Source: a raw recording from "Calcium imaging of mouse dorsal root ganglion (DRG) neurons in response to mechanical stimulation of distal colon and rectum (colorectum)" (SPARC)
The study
The authors keep the colorectum, spinal nerves and DRGs (T12 to S1) connected ex vivo in warm Krebs solution. They apply distension, mucosal shear and chemicals to the colorectum to characterize its sensory neurons and map where they lie.

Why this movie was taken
It is one of many recordings made to find which DRG neurons respond to each stimulus. This is the S1 ganglion of a male, 20.7 weeks, zymosan group (treatment details not given). The file name suggests graded distension (15 to 60 mmHg), but this is not certain; onset times are not recorded. VGLUT2 sensory neurons express GCaMP6f (brighter when calcium rises). Only a small share of a ganglion's neurons serve the colon. Top: widefield fluorescence, reduced in size. Bottom: the same field, aligned, showing each spot's rise over baseline relative to its surroundings (black none, white 4%), lightly smoothed. It hides field-wide changes; movement, focus shifts or debris can light it up, and rings or crescents are probably dust. 175 frames cover about 35 s (timed from this mouse's other recordings); one frame in 12 was kept, so brief events can be missed. Scale unknown.

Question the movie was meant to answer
Do any neurons in this ganglion change their calcium signal during the recording, and if so, which and when?

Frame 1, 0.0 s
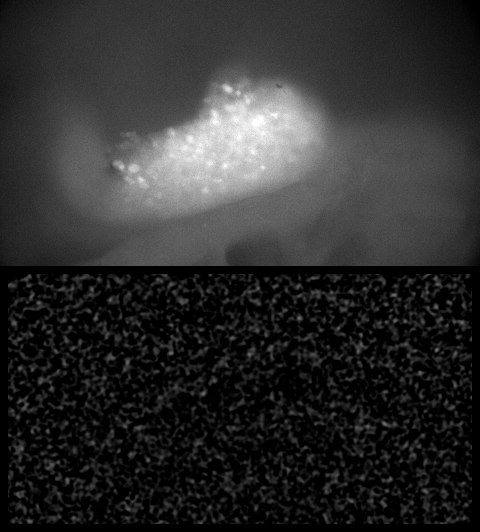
The S1 dorsal root ganglion holds the cell bodies of sensory neurons, each sending one axon branch to the periphery and the other to the spinal cord. Colorectal afferents at this level are known to travel mainly in the pelvic nerve. When the gut wall is stretched, mechanically gated channels in their endings depolarize them. Spikes run up the axon and invade the soma, where voltage-gated calcium channels open and GCaMP6f brightens within a fraction of a second, fading more slowly as calcium is cleared. The experiment asks which somata do this, probably during graded distension; in other work, intracolonic zymosan sensitizes such afferents, but how it was used here is not stated.

At the start, the VGLUT2 neurons appear quiet. Dozens of round somata stand out from the diffuse glow of deeper cells and neuropil, notably at the ganglion's tapered end and along its upper shoulder. That steady brightness need not mean firing: it mixes reporter expression, resting calcium and depth. The change map shows only fine-grained noise, no stronger over the ganglion than over the bath, so no soma is detectably above its baseline. Any responder should later emerge as a compact, soma-sized spot over the ganglion.

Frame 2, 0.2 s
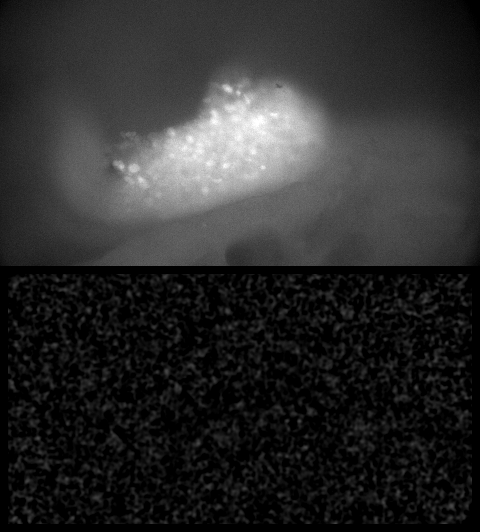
The VGLUT2 neurons remain quiet: no soma rises detectably above its baseline over this fifth of a second. The same somata stand out at the tapered end and upper shoulder with unchanged relative brightness, and the change map still holds only fine speckle, fainter than before and equally present over ganglion and bath. A couple of faint specks over the ganglion's blunt end are no stronger than this noise and are smaller than a soma.

GCaMP6f is fast enough that a burst of spikes invading a soma should show within such an interval, so strong firing probably did not begin here. A single spike, or activity in a deep, blurred cell, could still be missed. Sensory somata with intact axons usually fire little without a stimulus, so this silence fits a pre-stimulus baseline, but it would look the same if colonic afferents had not yet reached threshold.

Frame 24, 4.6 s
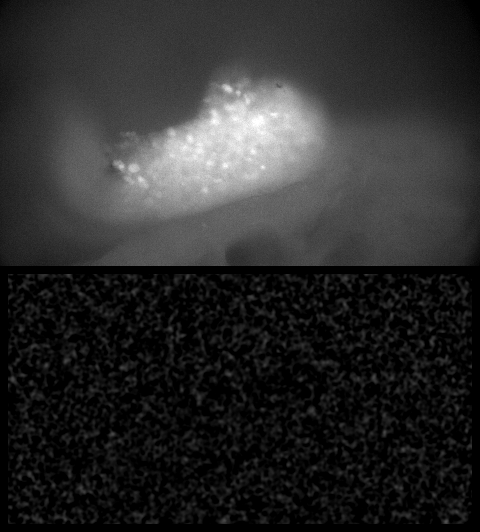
One neuron probably fired briefly about a second into the recording. A compact, roughly soma-sized spot in the middle of the ganglion, just inside the concave upper margin between the tapered end and the shoulder, brightened at 0.8 s, peaked about 4% above baseline at 1.0 s and decayed through 1.4 s, reaching baseline by 1.6 s. A fast rise and slower fall in one fixed place fits one or a few spikes loading a soma with calcium: in ganglia prepared this way, one spike usually lifts GCaMP6f by more than 3%, and the signal recovers within 1 to 2 s (PMC6513768). Drifting debris should have moved between samples. No distinct soma stands out there, so the cell is probably dim or deep. In another recording of this ganglion, the same place also flashes briefly.

A weaker, narrower spot farther toward the lower margin at 0.4 to 0.8 s barely exceeds the speckle. No other soma stands out through 4.6 s. The ganglion lies still throughout, giving no sign yet that the colon is being stretched, so the transient looks spontaneous, though this is a guess.

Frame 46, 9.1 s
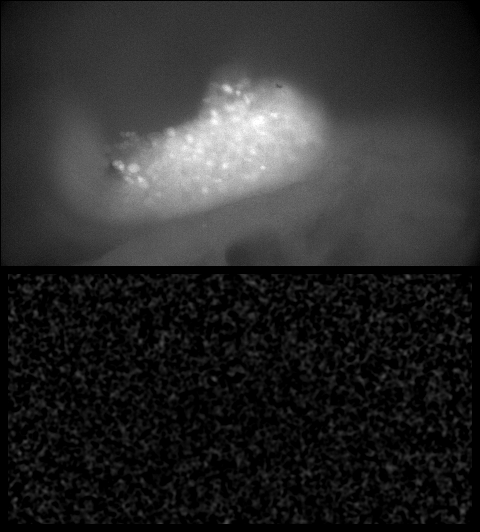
The colon is probably now being stretched gently, and one neuron near the lower margin probably fires briefly. At about 4.8 s the ganglion shifts very slightly in position or focus and holds there; in a second distension recording of this ganglion, a similar small shift comes at about the same time. Distension tugging on the nerves would explain it, and published work with this preparation starts with a 5-s step to 15 mmHg (PMC6513768), but the pressure itself is not recorded.

From 8.0 to 8.4 s a compact spot rises about 2% near the lower margin, a little past midway toward the blunt end. It is absent at 7.6 s and gone by 9.1 s. Three samples in one place argue against single-frame noise, and the shift is steady at that moment, so a few spikes in a dim or deep soma are the likelier reading.

A fainter spot on the lower side, nearer the tapered end, shows at 5.6 to 5.8 s. In the second distension recording, focused at another depth, that place brightens strongly, so this may be a blurred view of a stretch-sensitive neuron. The site active at 1.0 s does not flash again.

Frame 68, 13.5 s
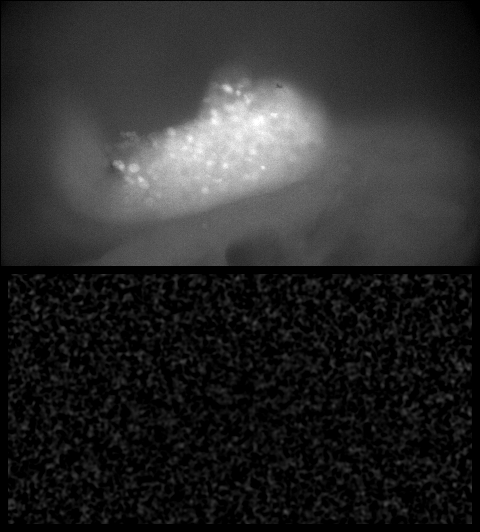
No neuron visibly fires from 9.1 to 13.5 s, although the stretch of the colon probably ends and then resumes. The ganglion slips back close to its resting position at about 9.7 s, lies still for under two seconds, and from 11.3 s shifts again, about twice as far as before, and holds. If the first shift was a 15 mmHg step, this fits the next one, to 30 mmHg; the order is inferred from the tissue's movement.

No soma rises clearly above the speckle, and none of the earlier sites lights up again. The somata at the tapered end and upper shoulder keep the same relative brightness, so their resting glow still looks like reporter level and resting calcium rather than firing.

Sustained firing should build calcium up across several samples, so well-focused somata are probably not being driven strongly by this degree of stretch. A lack of strong responders is not surprising: in other mice, S1 held only about 8% of the colorectal neurons found from L5 to S1, and visceral afferents near threshold may fire only a few spikes over seconds (PMC6513768). Higher-threshold or deep cells also remain possible.

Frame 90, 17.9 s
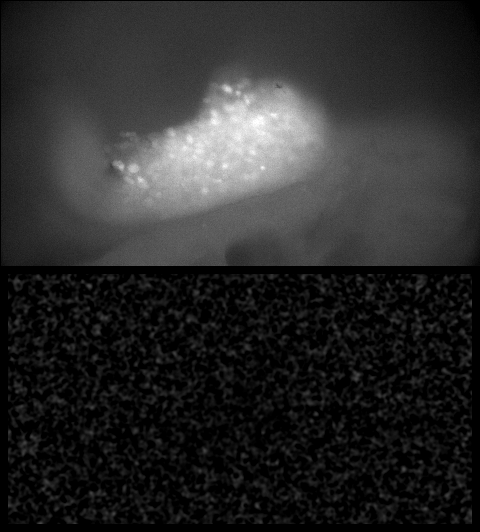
One small neuron on the lower side probably fires as the stretch is released. The ganglion's second shift holds until about 16 s and then largely reverses. From 16.3 to 17.5 s a compact spot stands one to two percent above its surroundings, strongest around 17.1 s and gone by 17.9 s. It is about as narrow as the smallest resolved somata and stronger than any speck off the ganglion at that moment. It lies well toward the tapered end from the site active at 8.2 s, so it is not a repeat of that event, but it matches the faint spot at 0.6 s.

In two recordings of this ganglion made during mucosal shear, the same place stays bright for many seconds, so this is probably a shear-sensitive afferent with endings near the mucosa. Fluid leaving the colon could have brushed those endings as pressure fell, but that is a guess, and slight jitter of the ganglion at these moments calls for caution.

No resolved soma holds raised calcium while the second shift lasts. Afferents firing throughout that stretch are therefore probably not among the well-focused cells; a rapidly adapting burst between samples would be harder to exclude.

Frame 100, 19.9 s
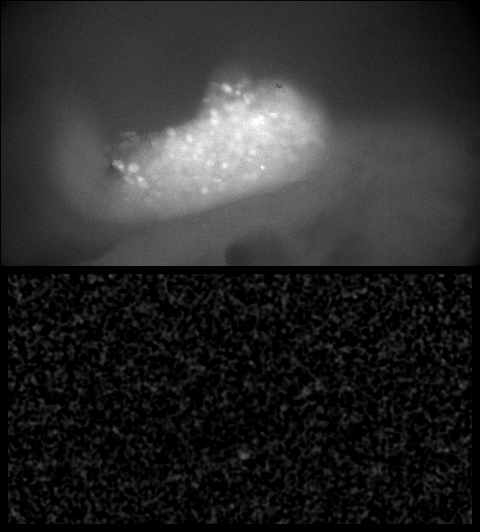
The same neuron that flashed at 8.2 s probably fires again near the lower margin, this time for about a second and during a stronger stretch. At about 18 s the ganglion shifts a third time, farther than before, as expected if the colon is distended to a higher pressure. The spot is absent at 18.5 s, present from 18.7 s, strongest around 19.1 to 19.7 s and weaker by 19.9 s, at the same place as before. A rise within a second of the shift, held across several samples, fits several spikes loading a soma with calcium, and a repeat in one fixed spot favours a cell over debris or noise.

Movement still clouds the reading. No distinct soma stands out there, a faint streak runs from the spot along the ganglion's edge at 19.5 s, weak patches appear over the blunt end, and lower cells come into sharper focus. However, other places along the same margin do not brighten like this, so displacement alone is a poorer explanation. A small weak spot within the shoulder's cluster at 19.3 to 19.5 s probably comes from the shift; otherwise the well-focused somata at the tapered end and shoulder remain quiet.

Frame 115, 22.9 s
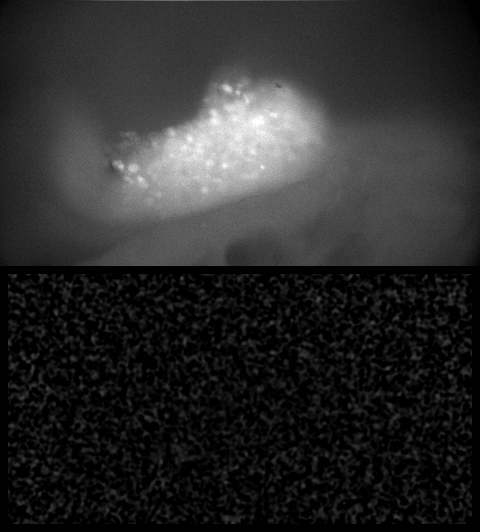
The lower-margin neuron returns to baseline while the ganglion stays displaced, which favours calcium clearance over movement. Its spot fades by about 20.3 s, yet the third shift holds until about 22.6 s; a spot made only by displacement should have lasted as long. It re-forms briefly and more weakly at about 21.9 s, perhaps a further spike or two, then disappears. A cell that adapts during a held stretch could behave this way, but the match to distension is inferred.

A second site, the one that showed faintly at 5.6 to 5.8 s, also flickers at 20.3 to 20.5 s. It is barely above the speckle and unresolved as a soma here, so it stays a weak candidate.

The loose patches near the blunt end behave differently: they change shape and place while the ganglion is displaced, as tissue moving through focus would, whereas a filling soma should stay compact and fixed. At 22.7 s the ganglion moves back and these patches are gone, probably because the stretch is released. The well-focused somata at the tapered end and shoulder show no convincing calcium rise, and by 22.9 s no neuron holds a raised signal.

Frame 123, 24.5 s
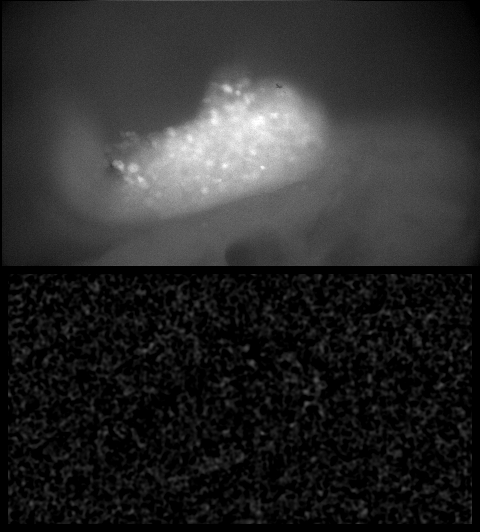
The VGLUT2 neurons stay quiet while the ganglion rests, and the colon is then probably stretched a fourth time. Through 24.1 s the ganglion lies near its resting position and the change map shows only uniform speckle. Between 24.3 and 24.5 s the ganglion moves sharply. Weak, irregular patches appear together over the blunt end and along the lower margin, while cells along the lower side and the small dark speck on the shoulder become crisper. A speck of debris does not sharpen because neurons fire, so a shift or tilt through the focal plane explains these patches better than calcium entry. None is a compact, soma-sized rise.

The lower margin is also where the candidate neuron brightened around 19.3 s. Now the margin lights up as a streak without a compact spot at that neuron's place, so the edge signal and the neuron's signal can be told apart.

The movement follows the previous release by less than two seconds, the same brief rest as before each earlier shift, so a programmed pressure step is a likelier cause than a chance contraction or the perfusion. The well-focused somata at the tapered end and upper shoulder show no distinct calcium rise.

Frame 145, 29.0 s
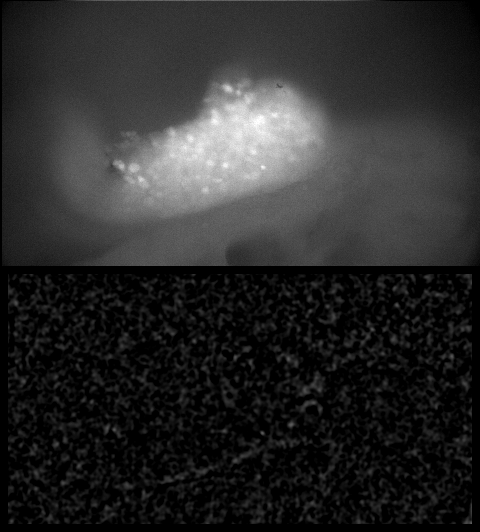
The lower-margin neuron may fire again, late in what is probably the strongest distension. The ganglion holds its largest displacement from 24.5 to 29.0 s. Through the first half, a thin line of signal follows the lower margin with no lasting spot at the neuron's place; from 27.2 to 28.8 s a compact spot rises there, strongest around 28.2 to 28.6 s, while the displacement hardly changes. A burst of spikes would explain this, but the spot sits on the bright edge line, so this third episode is less secure than the first two.

The other signals appear with the displacement and persist with it: the margin line, loose patches over the blunt end, a crescent that is probably dust, and small spots beside somata at the shoulder. Briefer specks come and go at the tapered end. Calcium entering separate cells should not draw the tissue's outline, whereas a small shift would. A compact spot just below the crescent, near a faint soma, behaves the same way, so displacement is the likelier cause there too.

A lasting pull from a distended colon could hold the ganglion like this. No well-focused soma shows a rise that can be separated from the shift.

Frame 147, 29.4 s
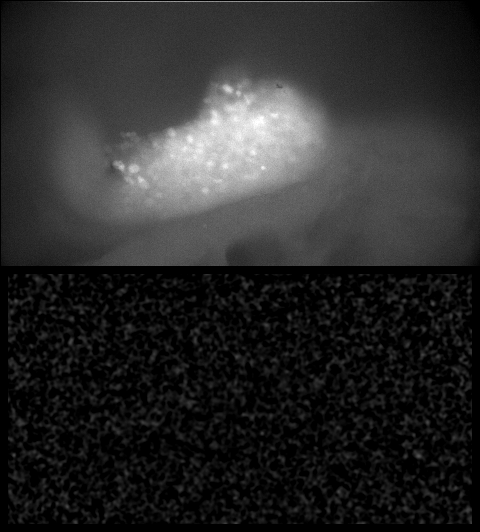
The ganglion springs back towards its earlier position and focus, taking the displacement signals with it, and no neuron starts to fire. The line along the lower margin and the crescent have largely faded by 29.2 s. A diffuse patch over the blunt end, the compact spot below it and the speck at the small bright cell linger weakly, and all are gone by 29.4 s. Meanwhile the dark speck on the shoulder and cells along the lower side soften again.

That compact spot appeared and disappeared with the tissue's outline, so it now looks even less like an active afferent. Calcium clearing from a soma should trail off on its own, without cells and debris changing sharpness too. The lower-margin neuron's spot had already faded by 29.0 s, just before the ganglion moved, which is weak support for treating it separately.

This was the fourth and largest shift. Like the others it lasted almost five seconds and ended abruptly, so the end of a 60 mmHg step, letting the nerve go slack, is the likeliest cause, although the pressure trace is not available.

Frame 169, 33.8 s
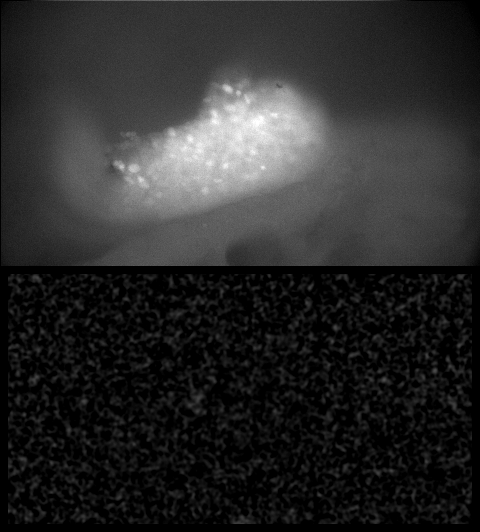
Two sites brighten weakly after the stretch has probably ended. The small lower-side neuron that rose around 17.1 s, just after the second release, shows again at 31.0 to 31.4 s, at the same place and about two seconds after the last release. A repeat in one fixed spot supports a real cell, though it is barely above the speckle. If it is shear-sensitive, residual flow in the emptying colon might drive it, but that is a guess.

In the middle of the ganglion, a faint, loose patch appears by 30.8 s just inside the concave upper margin, near a resolved soma, and stays in almost the same place through 33.8 s. It condenses into a compact spot at 33.0 to 33.4 s, which could be a brief burst on top of low-rate firing, or light from a deeper cell. The spot lies about one soma's width from the site active at 1.0 s, close enough for a neighbour or the same cell seen differently, but not a clear repeat.

The ganglion stays nearly still throughout, so movement is a weaker explanation than before. Even so, both signals are small, and all other resolved neurons stay quiet.

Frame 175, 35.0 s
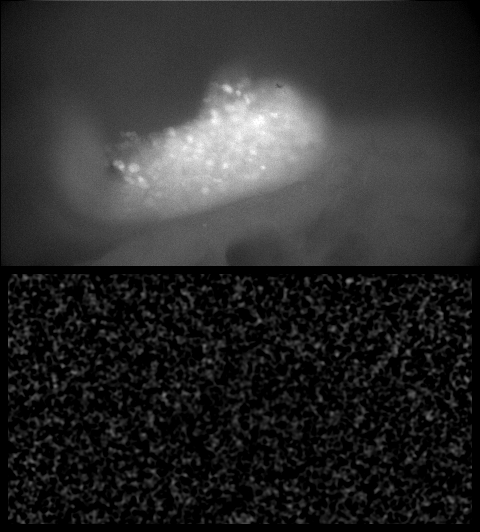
The recording ends with the VGLUT2 neurons quiet. The loose patch in the middle of the ganglion is still faintly there at 34.0 s but sinks into the speckle by about 34.4 s. A deep cell whose slow firing stopped could fade like this, and the ganglion is nearly still, but the signal is too weak to confirm. The speckle strengthens at 35.0 s over ganglion and bath alike, which is noise rather than calcium entering neurons.

Across 35 s, no well-focused soma shows a clear, sustained rise. A few small transients nevertheless recur in fixed places. The lower-margin site brightened at 8.2 s, from 18.7 to about 20 s and late in the largest shift, each time while the colon was probably distended; the smaller lower-side site rose around 17.1 and 31.2 s, after stretch was probably released. The mid-ganglion flash at 1.0 s came before any sign of stretch and looks spontaneous.

The ganglion's four graded shifts suggest that distension did take place, so the scarcity of strong responses is informative about the focused cells. It cannot show that S1 lacks stretch-sensitive neurons at other depths, nor reveal any effect of zymosan.

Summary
The S1 ganglion houses sensory somata whose peripheral axons include colorectal afferents. Stretch can depolarize their endings; spikes then invade the soma, open calcium channels and brighten GCaMP6f. Here the ganglion itself reports the likely stimulus: it shifts four times, at about 4.8–9.6, 11.3–16, 18–22.6 and 24.4–29.2 s, each time farther, with rests of under two seconds between. That matches rising 5-s pressure steps. Most VGLUT2 neurons stayed quiet throughout. A mid-ganglion cell flashed at 0.8–1.4 s, before any shift, probably spontaneously. A site near the lower margin brightened by about 2% at 8.0–8.4 s, again from 18.7 to about 20 s, briefly at 21.9 s, and perhaps from 27.2 to 28.8 s, always during a shift. A smaller lower-side site rose at 16.3–17.5 s and faintly at 31.0–31.4 s, after releases. The outline, blunt-end patches and small shoulder spots that light up from 24.5 to 29.2 s follow the displacement and are not calcium signals. The well-focused somata at the tapered end and shoulder never brightened separably from it.

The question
The movie answers this partly. A few neurons probably change their calcium signal, weakly and briefly. The best candidate for a distension response lies near the lower margin, because it repeats in one fixed spot and faded by about 20.3 s although the third shift lasted until 22.6 s; it is still visible at 19.9 s. No distinct soma stands out there, and movement accompanied the later episodes, so it is probable rather than certain. The frame at 29.0 s shows why caution is needed, because the tissue's outline itself lights up. The frames at 0.0, 9.1 and 35.0 s show only speckle. Strong, sustained firing in a well-focused soma is unlikely, but brief, weak or deep responses could be missed. Step times are inferred from movement, and no pressure trace confirms them.

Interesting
1. The four shifts grow in rough proportion to 15, 30, 45 and 60 mmHg, the steps published for this preparation (PMC6513768). A second distension recording of this ganglion shows a closely similar sequence, whereas two shear recordings do not. I am confident of the shifts and fairly confident that distension tugging on the nerve causes them. Simultaneous pressure recording, and distension with the nerve slackened, would test this.

2. The lower-margin candidate may be an afferent that fires a few spikes at several pressures and adapts. Confidence is moderate to low. In the second distension recording the same place also brightens during the third and fourth shifts, but again with movement. Repeated timed steps, every frame analysed and focus tracked against a calcium-insensitive marker should show whether one fixed soma responds; cutting the nerve should abolish it.

3. The smaller lower-side cell rises after release rather than during stretch, and its place stays bright for many seconds in two recordings during mucosal shear. It may be a mucosal afferent stirred by fluid leaving the colon; that link is a guess. Emptying the colon at different speeds, with flow measured, would test it.

4. Somata differ greatly in steady brightness, with conspicuous bright cells at the tapered end and shoulder. This could reflect reporter level, depth or high resting calcium. Confocal depth imaging, a calcium-insensitive reference and a final high-potassium challenge could separate these.

